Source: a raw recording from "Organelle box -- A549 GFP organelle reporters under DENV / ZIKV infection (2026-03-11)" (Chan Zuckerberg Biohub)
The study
Live A549 human lung adenocarcinoma cells, each well carrying one GFP-tagged organelle marker, were imaged in 3D every 6 hours on a spinning-disk confocal in two uninfected replicate wells, a dengue-virus well and a Zika-virus well.

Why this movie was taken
It is one field of many in a survey of organelle reporters under infection, not chosen for what it shows, and may be uneventful. This field is from dengue well C5. Left panel: GFP-tagged EDC4, a marker for P-bodies, as the archive's maximum projection, which may not span the cells' whole depth; gamma 0.7, and the brightest parts can saturate. Right panel: label-free phase of the same field, one plane. Scale 0.353 µm per pixel. Only 4 frames, at 0, 6, 12 and 18 h after the first; filming began a few hours after virus was added, with no dose given. No channel reports which cells are infected. Cells can move, divide or detach unseen between frames. Bleaching, drift and focus are not corrected. Fields of one well may overlap and are not independent replicates.

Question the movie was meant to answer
Do the distribution and brightness of the EDC4 signal, and the shape and number of the cells, change over 18 h in a dengue-virus well, and if so how?

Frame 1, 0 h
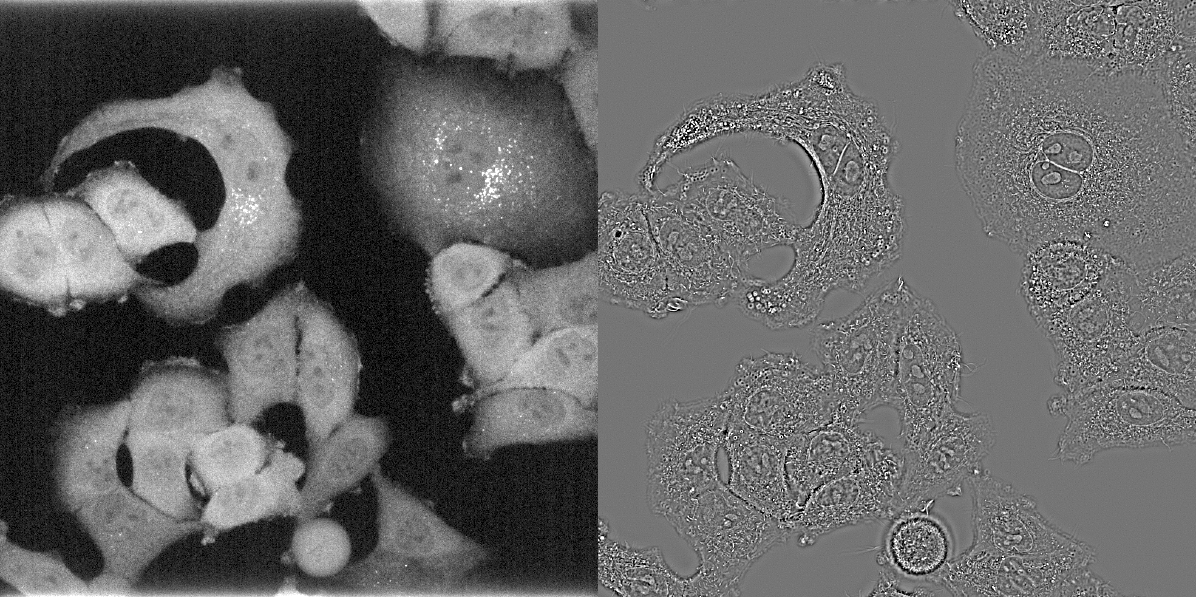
These A549 lung cancer cells carry GFP on EDC4, a scaffold that helps DCP2 and its partners remove mRNA caps before XRN1 degrades the transcript. EDC4 exchanges between a soluble pool and P-bodies, cytoplasmic condensates of decapping factors and repressed mRNA. Flaviviruses can disturb this system: in other work, their RNA stalls XRN1, leaving a resistant fragment [PMC3968743], and infection has been reported to disrupt P-bodies [PMC3939463]. The series asks whether EDC4 redistributes over 18 h in a dengue well. No channel identifies infected cells, so this frame is an early reference point, not an uninfected one.

Most EDC4-GFP is now diffuse. It fills the cytoplasm and extends into nuclei, where nucleoli stand out as darker patches, and most cells show few or no distinct puncta. Two large, spread cells differ, with many bright granules clustered beside their nuclei; in the larger one, further granules are scattered around the nuclei. Phase shows that both are binucleate, each with two nuclei pressed together. The granules may be P-bodies, but autofluorescent lysosomes could look similar.

Cells mostly adhere in flat islands separated by bare substrate. One of the binucleate cells is arched and curves around a gap beside its neighbours. One rounded cell with diffuse signal could be in mitosis or detaching; a single frame cannot distinguish these.

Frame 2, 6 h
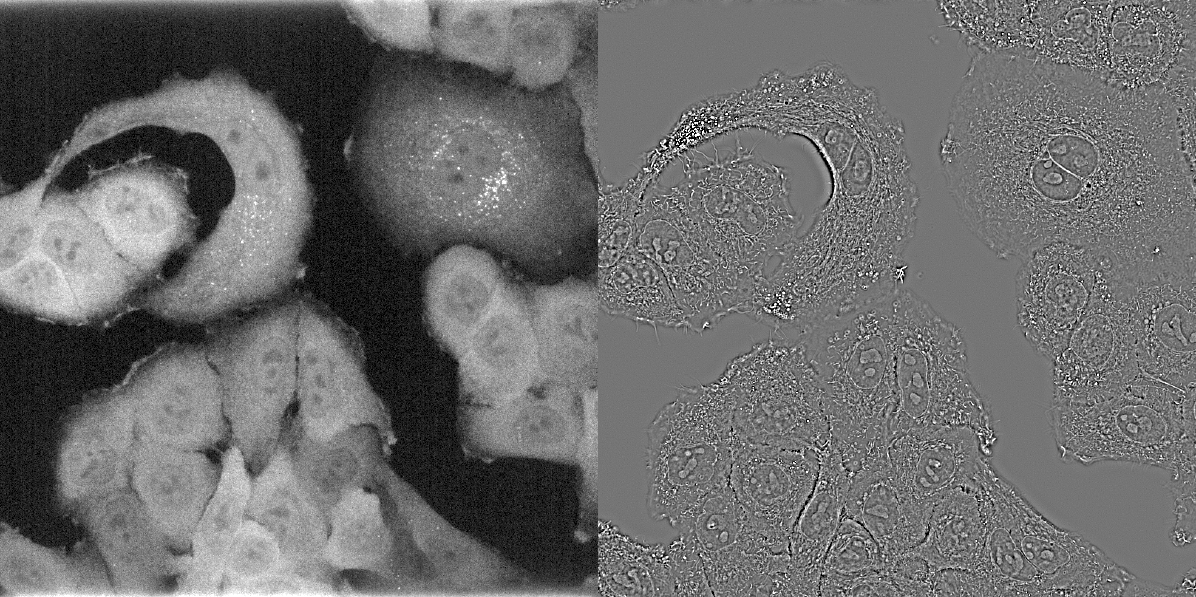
The lower island closes up: its cells spread and slide against one another, filling most of the gaps between them and leaving narrow seams, while its thin upper edge reaches the arched cell. Within the arch, the enclosed neighbour spreads too and nearly closes the smaller of two bare pockets, from about 230 to 70 µm². This is ordinary epithelial crawling and adhesion, with no sign of widespread cell loss. The rounded cell is gone and flat cells occupy its area. It may have divided and respread, or detached; the six-hour gap hides which.

EDC4 remains mostly diffuse, so there is no general shift into or out of condensates. The arched cell shows the clearest change: its compact cluster beside the nuclei has loosened, and the granules are now scattered about twice as far apart and are fainter in total, though no fewer can be told apart. The large binucleate cell keeps its bright cluster, with other granules around its nuclei. Granules may have dispersed as the arched cell reshaped, partly dissolved, or moved out of the captured depth, and bleaching could dim them. Dengue could contribute, but one cell of unknown infection status cannot show that.

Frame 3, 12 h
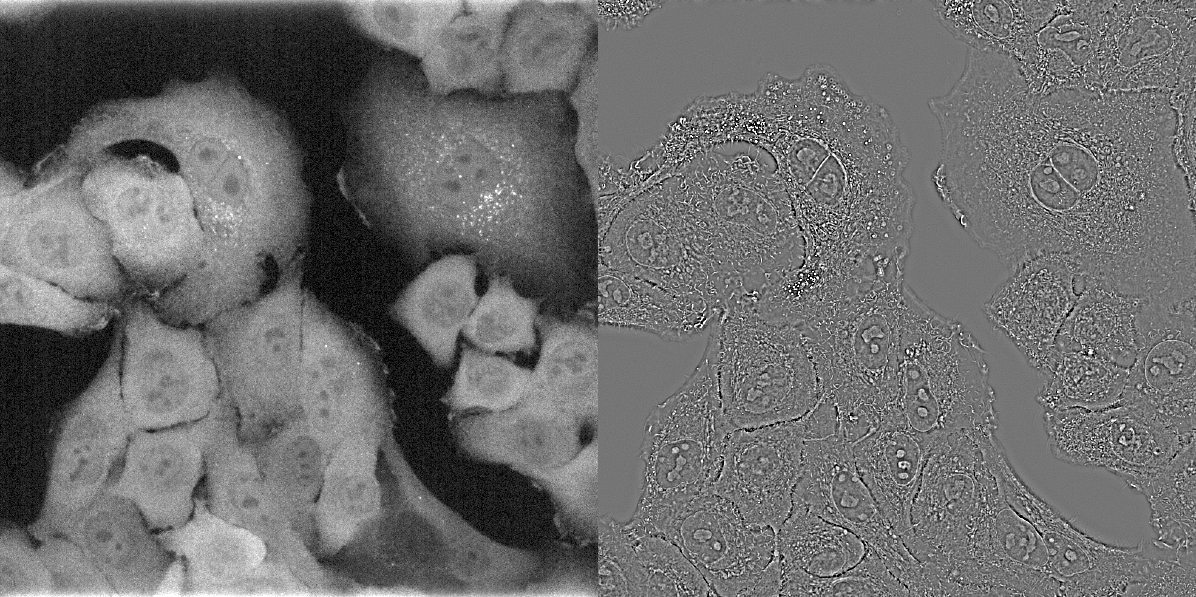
The arched cell spreads inward and its enclosed neighbour pushes out to meet it, shrinking the main bare gap between them from about 900 to 130 µm², a small crescent. The arched cell also broadens its contact with the lower island, first made by thin edges, leaving only a small opening there. Actin-driven protrusion and new adhesions probably drive this.

As it reshapes, its granules gather again into a more compact cluster beside its two nuclei, although their total signal is weaker than before. The regrouping favours repositioning with cell shape over complete dissolution at 6 h, perhaps along microtubules. Lysosomes would also cluster this way, so the granules' identity stays open, and partial loss, new condensation, bleaching or a change in captured depth remains possible. The large binucleate cell keeps its cluster.

Elsewhere EDC4 stays mostly diffuse, with only scattered puncta. Beside the large cell, three compact cells lie where two broader ones were, probably because one divided unseen. Small gaps separate them, but phase shows them still flat and largely touching, so this looks like division and rearrangement rather than death. Nothing here points clearly to dengue.

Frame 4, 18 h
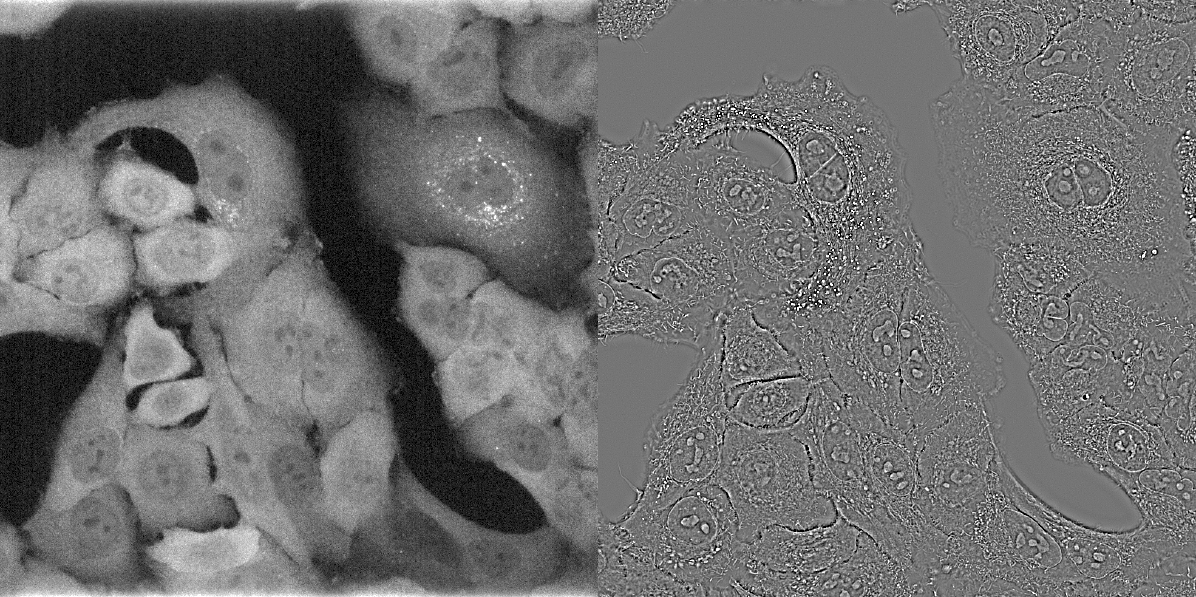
The cells appear to have proliferated. One broad cell in the lower island has been replaced by two compact cells, and two now lie where the arched cell enclosed one. These pairs are probably recent daughters, although mitosis itself fell between frames. Their stronger EDC4 signal probably reflects thicker, less spread cytoplasm rather than more protein. As the enclosed cell gave way to smaller ones, the bare gap beneath the arch widened again, from about 130 to 320 µm², partly reversing its earlier closure.

In the large binucleate cell, the granules that already lay around the nuclei now form a tighter ring, and the cluster on one side persists. The arched cell keeps a smaller cluster below its nuclei. This fits repositioning, though P-bodies and lysosomes remain indistinguishable here.

The small cells below the large cell have closed their gaps and crowd together. Phase now shows several closely packed nuclei there, some deeply indented or lobed, and boundaries between some of the cells are hard to find. They probably overlap as they pack in, but abnormal division or fusion is possible. There is no sign of widespread death. Across 18 h, EDC4 stays mostly diffuse. Bright granules become fewer, but a similar fall occurs in uninfected fields, so bleaching or focus may explain it. No dengue effect is evident, but infected cells are unidentified and most cells had few puncta to lose.

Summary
EDC4 is a scaffold for mRNA decapping that exchanges between a soluble pool and P-bodies. In most of these A549 cells, the GFP signal stayed diffuse from 0 to 18 h, with few puncta. Two large binucleate cells held many granules. The arched cell had a cluster at 0 h, looser and fainter puncta at 6 h, a tighter cluster at 12 h and a smaller one at 18 h. The larger cell had granules around its nuclei throughout, densest on one side, and they drew into a tighter ring by 18 h. Repositioning with cell shape probably explains the changing arrangement. Granule signal in both cells was lower at 18 h than at 0 h, which bleaching, focus or exchange with the soluble pool could explain.

The cells meanwhile crawled, spread and adhered. The lower island filled its gaps and touched the arched cell by 6 h, and the contact broadened by 12 h. Compact cells replaced broader ones beside the large cell by 12 h and in two further places by 18 h, probably through unseen divisions, and the gap beneath the arch widened again. A rounded cell seen at 0 h was gone by 6 h; its fate is unknown.

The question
Partly answered. EDC4 stays mostly diffuse, and its distribution changes clearly only in the two granule-rich cells: compare 0, 6 and 12 h for the arched cell, and 12 with 18 h for the larger one. The brightest puncta fell by about half and the diffuse signal by about 14%. Three fields from two uninfected wells showed a similar or greater fall in bright puncta and a 14–18% fall in diffuse signal, so neither points to dengue; bleaching is a likely cause. Cells change shape continually and cover about half the field at 0 h and two thirds at 18 h. Cell number appears to rise, although migration across the field edge may contribute; the uninfected fields also fill in. Whether dengue causes any change is not answered: infected cells are unidentified, the comparison is small, and sparse puncta make loss hard to detect.

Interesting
1. Both granule-rich cells are large, flat and binucleate throughout. They may be polyploid or senescent, with more P-bodies or autofluorescent lysosomes. The association rests on two cells and is not general: in uninfected fields, one spread cell with a single nucleus has granules, while a large binucleate cell has few. Granules therefore do not require infection. Test with DCP1A staining, LysoTracker, untagged cells and senescence-associated β-galactosidase.

2. The diffuse signal extends into nuclei but is weaker in nucleoli, in uninfected cells too. Some EDC4-GFP may be nuclear, or cleaved GFP or autofluorescence may contribute. Confidence in the pattern is high, but its source is unknown. Test with untagged cells, single optical sections and a GFP immunoblot.

3. The arched cell keeps a smooth, concave edge around the gap, which shrinks from about 900 µm² at 6 h to 130 at 12 h and reopens to 320 by 18 h, when two compact cells occupy the enclosed area. An actin cable may hold this edge while rounding for division releases its neighbour's contact. The sequence is visible, but the mechanism is a guess. Test with labelled actin, minute-scale imaging and myosin inhibition.

4. At 18 h, the cells below the large cell have crowded nuclei, several indented or lobed, with some boundaries hard to see. Overlap is the simplest reading; abnormal division or fusion is possible. A link to dengue is untested. Test with membrane and DNA dyes in optical sections, plus staining for viral protein.

